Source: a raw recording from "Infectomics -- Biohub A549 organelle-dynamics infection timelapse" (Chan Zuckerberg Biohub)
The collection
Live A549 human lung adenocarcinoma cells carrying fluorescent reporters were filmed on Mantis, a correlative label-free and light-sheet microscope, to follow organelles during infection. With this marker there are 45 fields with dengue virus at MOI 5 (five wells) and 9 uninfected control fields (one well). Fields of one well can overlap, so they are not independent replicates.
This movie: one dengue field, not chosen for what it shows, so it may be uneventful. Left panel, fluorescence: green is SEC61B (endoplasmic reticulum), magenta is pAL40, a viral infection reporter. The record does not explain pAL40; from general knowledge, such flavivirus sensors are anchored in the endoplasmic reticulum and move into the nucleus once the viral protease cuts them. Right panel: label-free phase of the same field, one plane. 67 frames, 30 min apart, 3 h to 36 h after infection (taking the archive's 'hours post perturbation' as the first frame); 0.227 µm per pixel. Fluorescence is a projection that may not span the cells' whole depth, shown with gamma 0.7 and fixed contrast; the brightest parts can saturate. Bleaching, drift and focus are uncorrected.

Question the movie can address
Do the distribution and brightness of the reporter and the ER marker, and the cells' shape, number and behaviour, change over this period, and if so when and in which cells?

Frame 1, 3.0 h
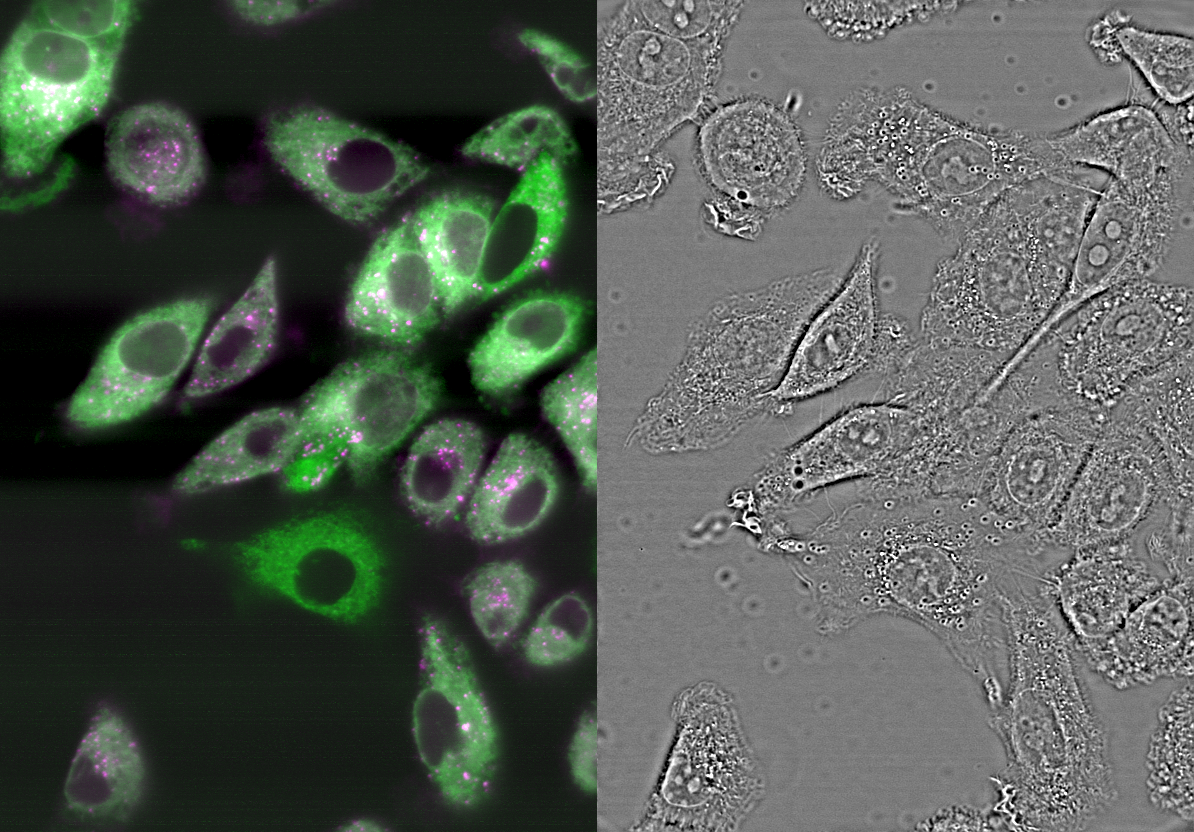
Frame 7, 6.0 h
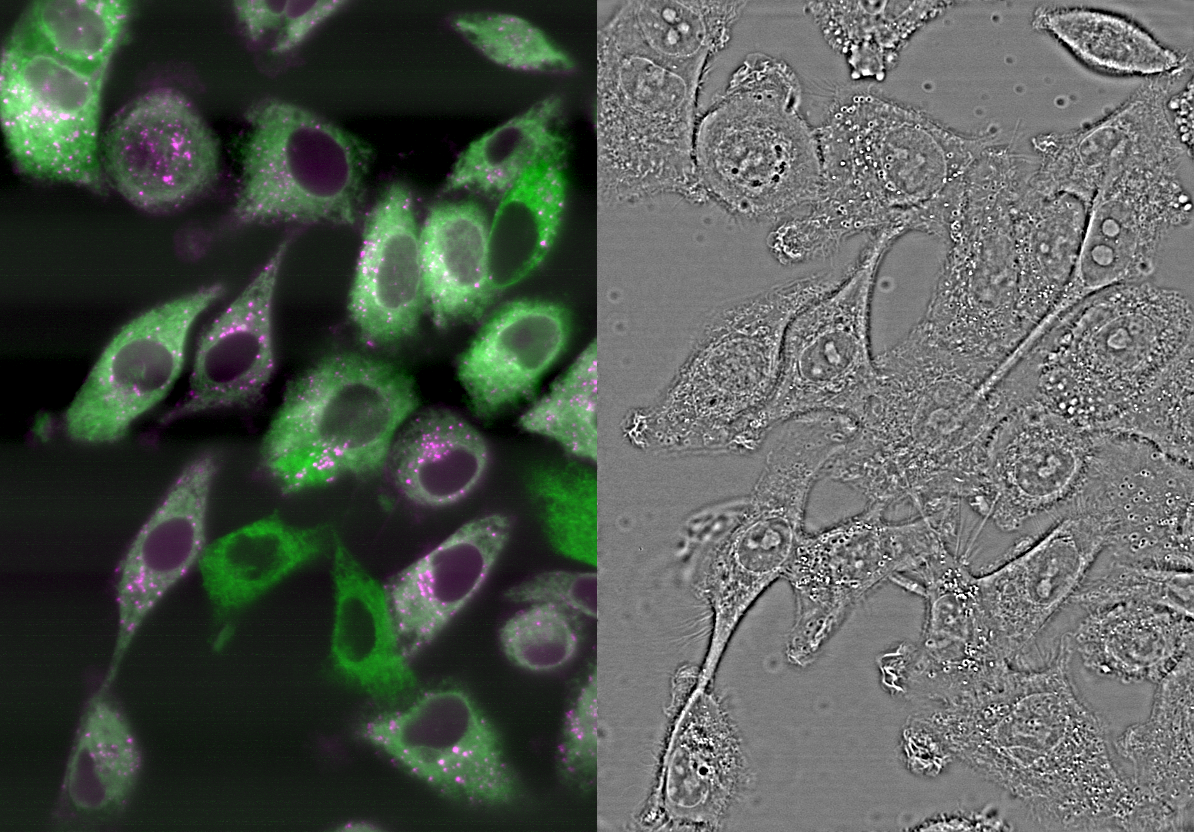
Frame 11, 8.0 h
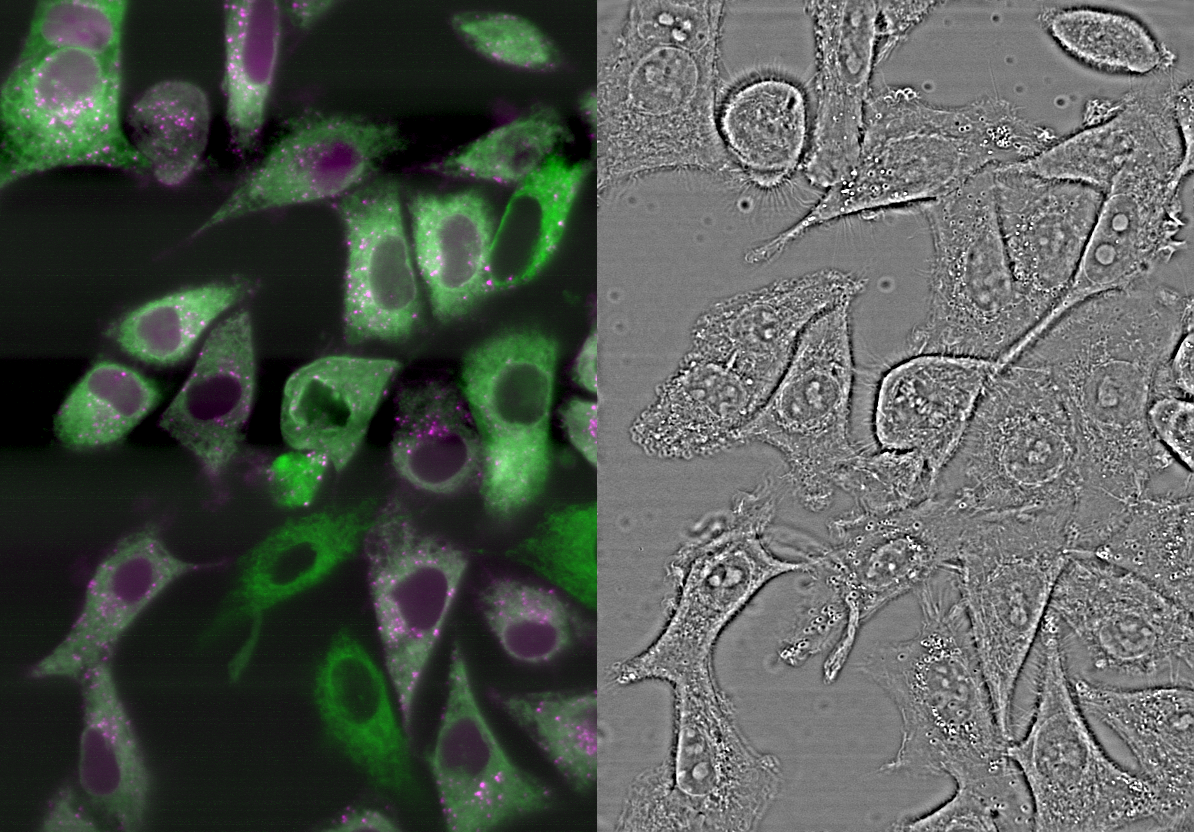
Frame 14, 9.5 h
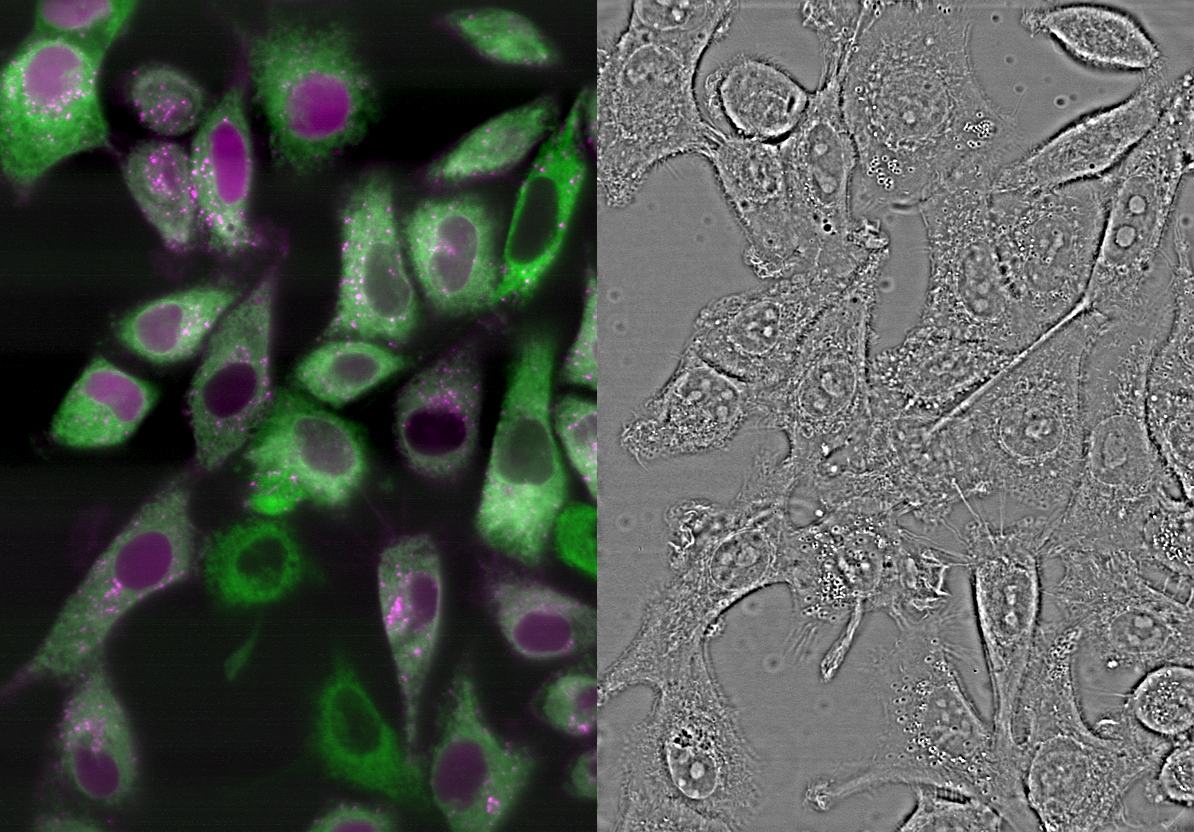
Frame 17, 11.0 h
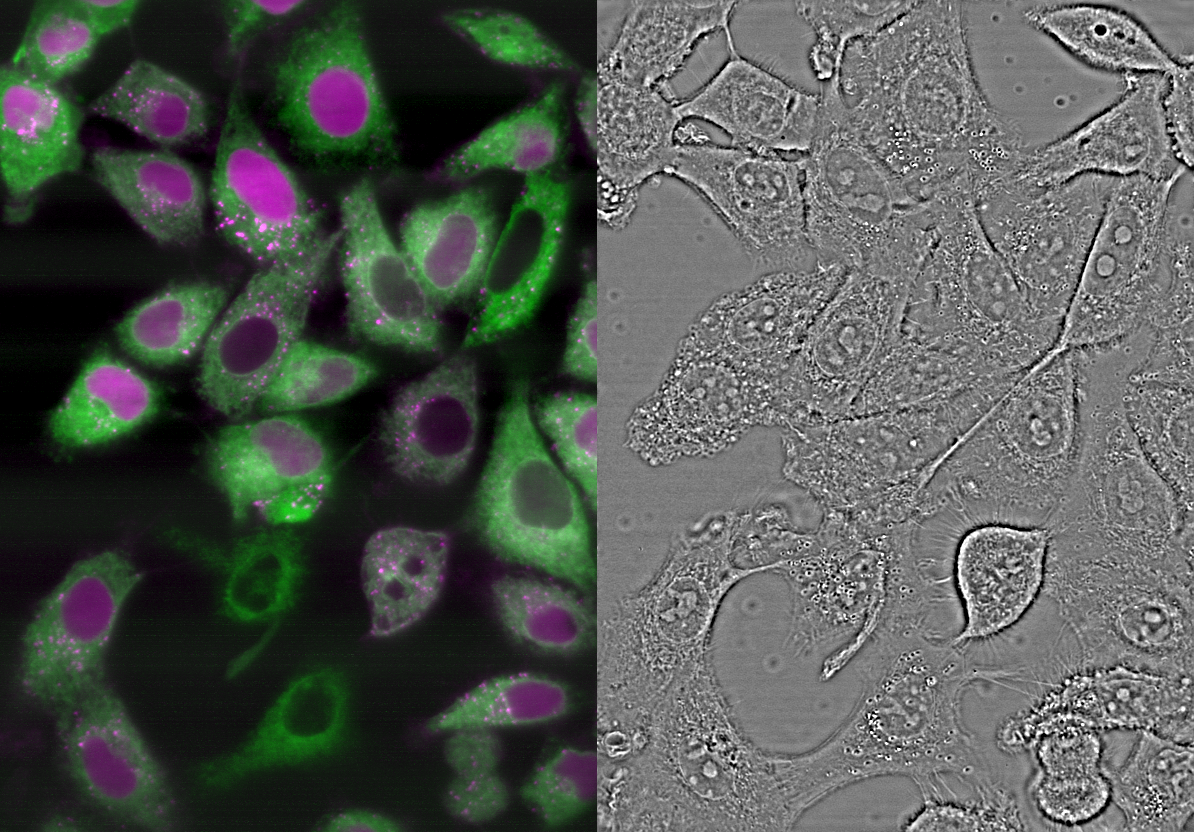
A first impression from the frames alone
Two matched neighbours take opposite courses: one fills its nucleus and gathers dense ER, the other never does, even after mitosis. Seen: at 3 h the two cells touch and have similar SEC61B and pAL40, both with puncta. One gains nuclear pAL40 from about 9.5 h, builds a dense one-sided SEC61B mass and divides at 32-33 h with bright nuclei. The other keeps pAL40 over its ER, dims in SEC61B to an even, spread ER without a dense patch, and divides at 34 h with nuclei still dim. Known: uncleaved sensor should stay ER-anchored through mitosis. Inference: the pair separates reporter cleavage from reporter level, well conditions and illumination, and suggests that dense juxtanuclear ER goes with protease activity. The dim cell could be uninfected, restrict replication, or carry an uncleavable reporter. It stays unconverted beside converted cells for more than 20 h, including one that lyses.

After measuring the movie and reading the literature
Neighbouring cells differ: one infected, one apparently not
Two touching cells that look similar at 3 h diverge: one switches on the dengue infection reporter and packs its endoplasmic reticulum beside the nucleus, while the other does neither through 36 h and one division, most simply because it was never productively infected.

The first reader's contrast is real for the one pair it names. Two touching A549 cells have similar SEC61B and punctate pAL40 at 3 h, the converter slightly brighter. In it, nuclear pAL40 rises from about 9.5 h and ends roughly twenty-fold above its cytoplasm, a floor because the nucleus saturates. In the other, the nucleus stays darker than the surrounding ER. Both divide, at 32-32.5 h and 33.5 h: two of two daughters are bright in the first, two of two dim in the second. That suits an uncleaved, membrane-anchored sensor, since mitosis alone should not free the fluorescent part (inference).

The ER of the pair also diverges. The converter has a one-sided juxtanuclear mass by about 16.5 h; the nonconverter's ER stays even. The nonconverter's dimming is mostly not specific, because uninfected fields lose about half their SEC61B signal.

How far does the ER link reach? Converters differ from uninfected cells: 53 of 67 against 2 of 17 exceed the same unevenness score, and all four dengue fields exceed both control fields, though the controls come from one well. Converters are not shown to differ from nonconverters within infected wells: a first comparison gave P=0.02 with six cells, but only three had sound outlines and then P=0.17. The ER score also does not track nuclear reporter level. Two scored reporter-negative cells fall on either side, one control-like and one converter-like. So the movie supports a more uneven ER in infected-well converters than in uninfected cells, and does not show that protease activity causes it. A projection also cannot separate dense ER from thicker cytoplasm.

Nonconverters recur in two of three other dengue movies: two adjacent cells in B3 that become four, and an edge cell in B2. Overall 6 of 79 reporter-bearing cells are unconverted at 24.5 h, an effective MOI near 2.6 if they are simply cells that virus missed. Staying dim for 20 h beside converted cells, one of which breaks up, does not show resistance, because second-round infection would barely register by 36 h (inference). Not being productively infected is the simplest reading, at about 75%. Restriction, interferon protection and a defective reporter are untested; all need staining or sequencing.

No paper accompanies the data. PMC9640912 already reports dengue-driven nuclear entry of such a reporter from about 8 h with rising perinuclear ER signal, both absent in mock cells, and PMC10754076 describes perinuclear ER concentration for Zika. What is left is one clean side-by-side pair, followed through division.

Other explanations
(1) Exposed but restricting, or interferon-protected (about 12%). For: A549 is interferon-competent (established knowledge); B3's four nonconverters are adjacent kin. Against: nothing requires it; adjacency also follows from division and position. Untested.
(2) Uncleavable or NLS-defective reporter in an infected N (about 6%). For: optically possible. Against: N also lacks the ER mass, in the other channel. That argument is weaker than in the first draft, because the ER score does not separate nonconverters from converters as a group (P=0.17).
(3) Reporter cleavage or expression, not infection, makes the ER mass (about 5% as full cause). Test run on reporter-negative cells: 2 of 3 attempted could be segmented, scoring 1.83 (control-like) and 3.44 (converter-like). One reporter-negative cell in B2 has dense, vacuolated juxtanuclear ER at 36 h. So uneven ER can occur without visible reporter, which speaks against this rival, but the counts are tiny and these cells' infection status is unknown.
(4) Projection, focus, illumination or bleaching (under 2% for the 20-fold reporter difference). The cells touch and share frames; saturation understates C. For the ER mass alone the chance is larger: a projection cannot tell concentrated ER from a thicker part of the cell, and C is the more compact cell.

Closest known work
Nearest: PMC9640912 (opened in passages). Same: ER-anchored, NLS-bearing flavivirus protease reporter with an ER marker, live dengue infection; nuclear signal from about 8 h and perinuclear ER signal rising with it, neither in mock cells (text and captions of Figs 7-8). Different: U2OS, MOI 10, luminal KDEL marker, 20-24 h, mock cells as the comparison; the passages read describe no unconverted neighbours in an infected well and no divisions. Left as new: only the side-by-side pair in one well, in A549 with SEC61B, followed through division.
PMC10754076 (opened in passages). ER gathers into a dense perinuclear main replication compartment holding NS proteins and dsRNA; Zika in the passages read, no protease sensor.
PMC12336820 (opened in passages). Same reporter family, nuclear signal from about 12 h in dengue-infected U2OS.
PMC9682998 (not opened, abstract only). Interferon-mediated bystander protection in A549, other viruses.

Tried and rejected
Converter v nonconverter ER difference as a group claim: dropped after the quality-gated repeat (P=0.17, n=3). Dimming of SEC61B as special to N: rejected, controls dim by about half and ring levels do not differ by class at 24.5 h (P=0.95). Early cleavage in C at 3 h: due to the reporter-negative neighbour in the ring. Dose relation between nuclear pAL40 and ER score among converters: none (rho 0.02, P=0.90, n=73), a result against a graded link, though saturation limits it; published work does report a correlation. Control outliers: 4 of 34 control nuclei exceeded ratio 2 with ragged outlines, 0 of 17 after gating; gating leaves only 3 cells in control other6. First statement that reporter-negative cells show only mild ER crescents: corrected, since one of two scores 3.44. One out-of-focus control frame (other7, frame 56) was not used for cell scoring.

